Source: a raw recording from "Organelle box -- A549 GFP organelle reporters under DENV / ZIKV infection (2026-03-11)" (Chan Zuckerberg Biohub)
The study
Live A549 human lung adenocarcinoma cells, each well carrying one GFP-tagged organelle marker (six markers in all), were imaged in 3D every 6 h on a spinning-disk confocal in two uninfected wells, a Dengue-virus well and a Zika-virus well. The collection pairs organelle reporters with label-free phase, so that organelles can be compared with and without infection.

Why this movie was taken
It is one uninfected control field (well A2) of the LAMP1 set, which has 17 control, 9 Dengue and 9 Zika fields. Left: GFP-tagged LAMP1, a marker for lysosomes, as a maximum projection that may not span the whole cell depth; gamma 0.7, fixed contrast, brightest parts can saturate. Right: phase of the same field, reconstructed from brightfield, one plane. 0.353 µm per pixel. Four frames at 0, 6, 12 and 18 h after the first frame; filming began a few hours after virus was added to the infected wells. Cells can move, divide or detach unseen between frames. No correction for bleaching, drift or focus was added. Machine-predicted nucleus and membrane channels are not shown. Fields of one well may overlap and are not independent replicates. The field was not chosen for what it shows.

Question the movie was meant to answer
Without virus, how do the amount and distribution of LAMP1 signal and the shape, number and position of the cells compare across 18 h?

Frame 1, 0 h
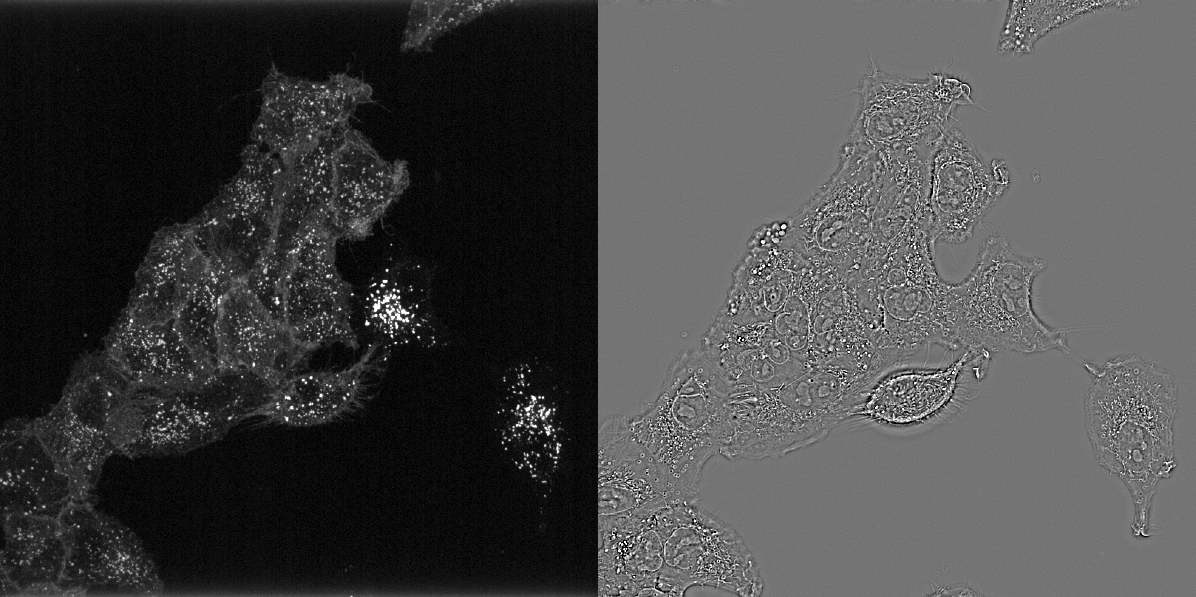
These A549 lung adenocarcinoma cells are epithelial-like cells that tend to grow in attached islands. LAMP1 is a heavily glycosylated membrane protein of lysosomes and late endosomes. It is made in the ER and passes through the Golgi, reaching lysosomes directly or by way of the plasma membrane and endocytosis. Motors carry lysosomes along microtubules between the cell centre and periphery. This uninfected field sets the baseline of lysosome amount, placement and cell growth against which Dengue and Zika effects can be judged.

The cells look healthy: most are spread flat in one cohesive island, with intact nuclei and nucleoli in phase. Most carry many small LAMP1 puncta scattered through the cytoplasm, plus weaker signal along cell borders, ruffles and fine protrusions, so some of the reporter is at the surface. Two cells differ, one at the island's edge and one isolated. Their puncta are far brighter, clustered beside the nucleus in the edge cell, yet their surfaces are almost dark. Simple overexpression would be expected to raise surface signal too, so these cells probably differ in reporter trafficking or lysosomal retention; saturation exaggerates punctum size. A thick, spindle-shaped cell fringed with fine fibres is less spread, perhaps migrating or rounding toward division.

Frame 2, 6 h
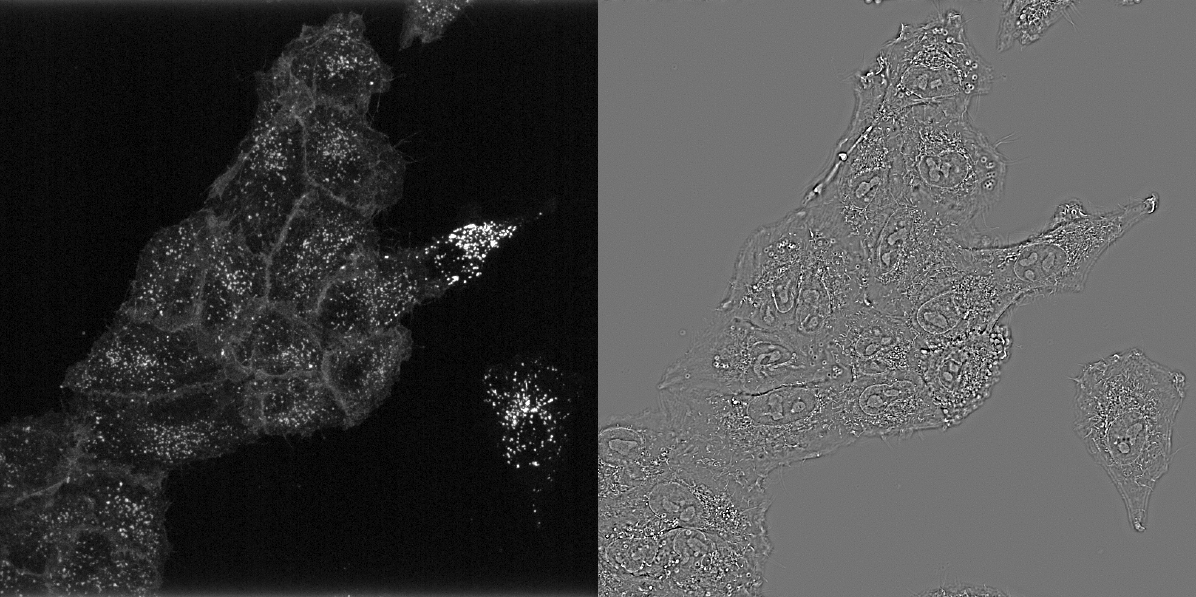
The island stays cohesive while its cells spread, crawl and rearrange: it covers more of the substrate (cells fill about 44% of the field, from 36%), the top pushes outward, and neighbours now meet along longer, straighter borders. LAMP1 signal traces those borders more clearly, probably because two surface membranes stand side by side there; this alone does not show more surface reporter. Puncta remain numerous, but in several upper cells they gather closer to the nucleus, consistent with more inward transport along microtubules, although changing cell height could contribute.

The bright edge cell, still broadly attached to the island, has stretched outward into a pointed process and lost its thin link to the isolated cell. Its lysosomes crowd between nucleus and tip, so they have been repositioned as the cell changed shape. Both bright cells keep their dark surfaces, supporting a lasting difference between cells. The isolated cell has hardly moved, but many of its lysosomes now lie in spokes around one spot beside the nucleus, as expected if they ride microtubules fanning out from a centrosome there.

The spindle-shaped cell is no longer recognisable. Flat cells and one compact cell with a knobbly, probably blebbing rim occupy that margin; the compact cell could be the spindle cell respreading, or a daughter after an unseen division.

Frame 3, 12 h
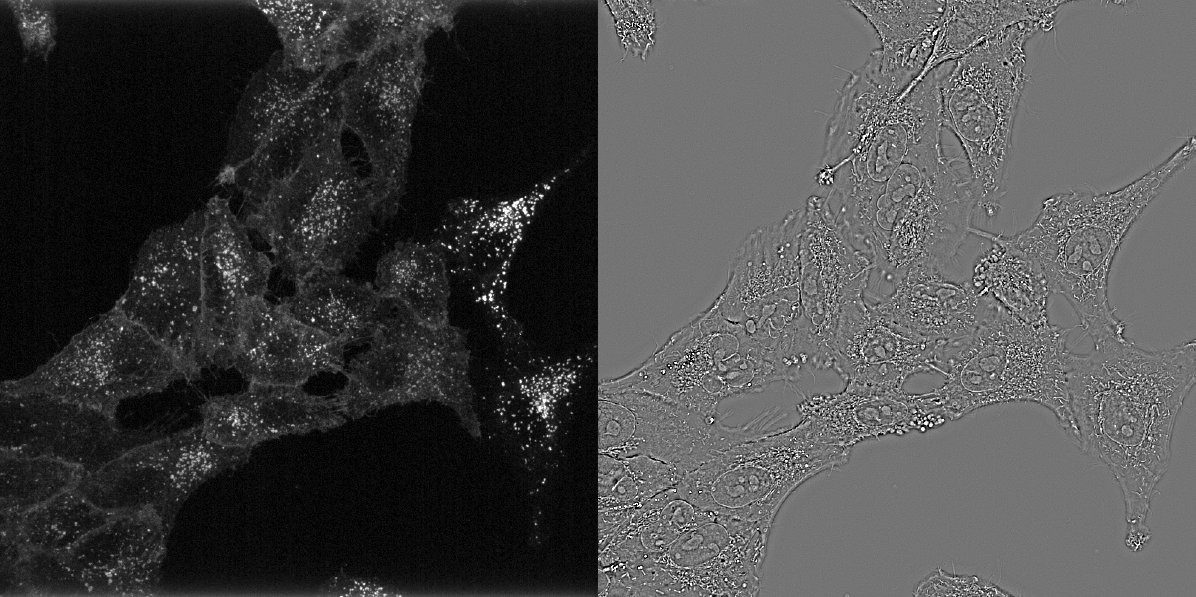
The island is loosening as its cells pull in different directions. Gaps have opened between neighbours, empty in both LAMP1 and phase, and fine fibres cross some of them. These are probably retraction fibres or filopodia, left where actomyosin tension and crawling exceeded cell adhesion. Most cells remain flat with intact nuclei and together cover still more of the field (about 53%), so this looks like spreading, migration and remodelling rather than death. A compact, knob-rimmed cell now sits between the island and the bright edge cell; it may be the one seen at the margin before. Many long, straight LAMP1 borders have gone where neighbours separated or rearranged, which fits the idea that paired surface membranes made them bright.

The bright edge cell has spread into several processes and given up its broad attachment, keeping contact with the compact cell and a fine fibre to the upper cells. One process reaches the formerly isolated cell, which has stayed nearly in place but spread until its flank meets the island too. The edge cell's crowded lysosomes now extend along those processes, probably through outward microtubule transport, with cell spreading also separating them. The weaker crowding need not mean less LAMP1: fewer puncta saturate, but the summed signal of the cell shows no fall. Within the island, lysosomes gather near the nucleus in some cells and stay scattered in others, so there is no uniform inward shift.

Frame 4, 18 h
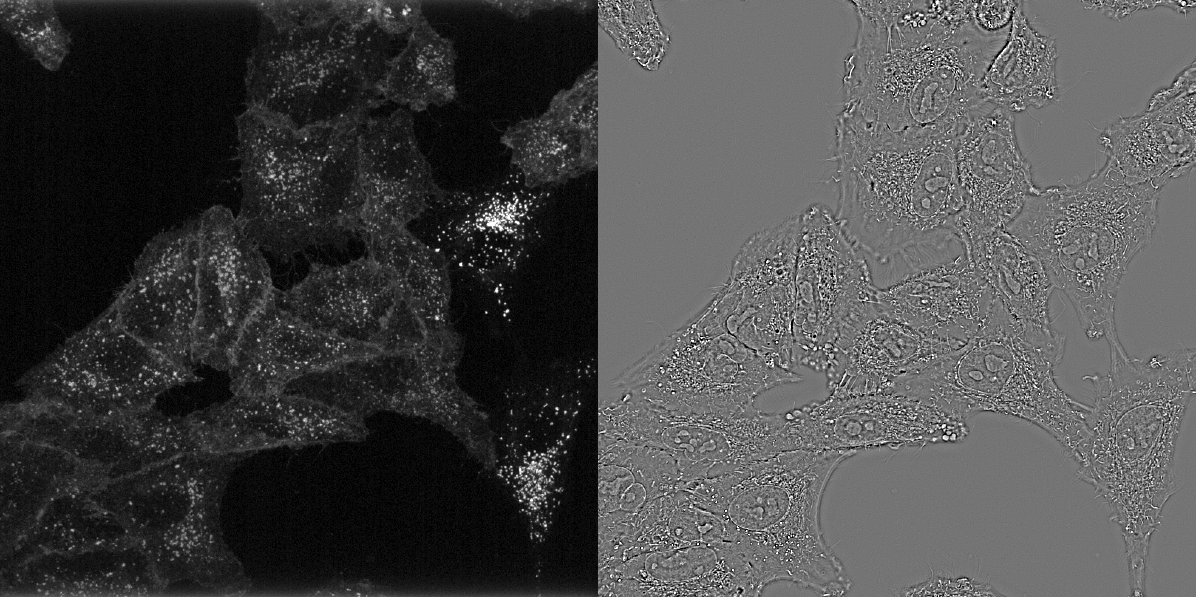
The island is partly re-knitting, so the loosening at 12 h was reversible remodelling rather than steady dispersal. Several gaps have closed, the largest has shrunk by about half (from roughly 500 to 270 µm²), and paired LAMP1 borders reappear where neighbours meet. The cleft between the upper cells and the rest has widened locally, bridged by fine fibres, so adhesion and pulling remain in competition. The compact cell beside the edge cell appears to have flattened and lost its knobs, which fits reversible blebbing better than death.

The bright edge cell has withdrawn its long process, and most of its lysosomes have regrouped beside the nucleus, with a few left in the process toward the isolated cell. Retraction probably carried them inward, perhaps helped by dynein. The edge cell now meets the island along a broader front, touches a pair of cells that moved into view, and keeps a thin link to the formerly isolated cell. That cell also stays joined to the island, and its lysosomes have crossed to the other side of the nucleus, toward its tapering tail.

Over 18 h, these uninfected cells stay mostly flat, with no obvious widespread loss. They spread from about 36% to 60% of the field, while visible nuclei rise only from about 17 to 21. LAMP1 signal per covered area falls by about a quarter but its total rises by a similar fraction, as expected if flatter cells thin the signal, with bleaching possible. Lysosome placement varies with cell shape, so clustering alone would be weak evidence of infection. A small round body at the top margin could be a rounding cell or a dying one.

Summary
LAMP1 sits in the membranes of lysosomes and late endosomes, with some at the cell surface. Motors place these organelles along microtubules, while adhesion and actomyosin tension set cell shape. At 0 h, most of these uninfected A549 cells form a cohesive island with scattered LAMP1 puncta and faint surface signal; an edge cell and an isolated cell have much brighter puncta and almost dark surfaces. By 6 h the island has spread and rearranged, neighbours share longer LAMP1-marked borders, puncta gather nearer the nucleus in several cells, and the edge cell stretches with its lysosomes crowded toward its tip. By 12 h gaps open, crossed by fine fibres, the edge cell's lysosomes extend along several processes, and the isolated cell has joined its neighbours. By 18 h several gaps have closed, while the cleft below the upper cells has widened; the edge cell has retracted and its lysosomes have regrouped beside the nucleus. Force generation and motor transport are inferred, not seen.

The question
The movie answers this partly. Cells spread steadily, from about 36% of the field at 0 h to 60% at 18 h, while visible nuclei rise only from about 17 to 21, so each cell tends to cover more ground. LAMP1 signal per covered area falls by about a quarter, whereas the field total rises by about a quarter because more of it is covered; three other uninfected fields also spread and lose signal per area. Thinner cells and possible bleaching could both explain that fall, and gamma and saturation keep these figures approximate. Distribution varies between cells and over time, most clearly in the two bright cells, without a shared shift toward nucleus or periphery. Most cells stay flat with intact nuclei, but their outlines and contacts change, especially from 6 to 12 h and again by 18 h. Cells cross the field margins, and 6 h gaps hide identities and divisions, so growth cannot be measured. One field cannot represent the well or establish a virus effect.

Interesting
First, the two cells with bright puncta keep dark surfaces throughout. They were joined by a thin link at 0 h, so they might be related and share altered reporter trafficking or processing. A similar bright-punctum, dark-surface cell appears in a field of the other uninfected well, so this may be a recurring minority in the culture. The difference is clear; its cause and their kinship are guesses. Surface LAMP1 staining without permeabilisation, total LAMP1 staining, an unlabelled-cell autofluorescence control and lineage tracking would test this.

Second, the edge cell's lysosomes follow its extension and retraction between 6 and 18 h, and those of the isolated cell cross from one side of the nucleus to its tail side between 12 and 18 h. Shape may carry them passively, or motors may reposition them. The association is fairly clear in the edge cell; the mechanism is not. Minute-scale imaging with microtubules labelled, with and without dynein or kinesin inhibition, could separate these.

Third, some refractile round bodies at cell margins, such as those on the elongated cell at 12 and 18 h, lack obvious matching bright LAMP1 puncta. They could be blebs, lipid droplets or macropinosomes. Knobs around a compact cell at 12 h are gone from the flat cell in its place at 18 h, which favours reversible blebs there. Confidence is low because one phase plane is compared with a projection; membrane, lipid-droplet and dextran-uptake labels would distinguish them.

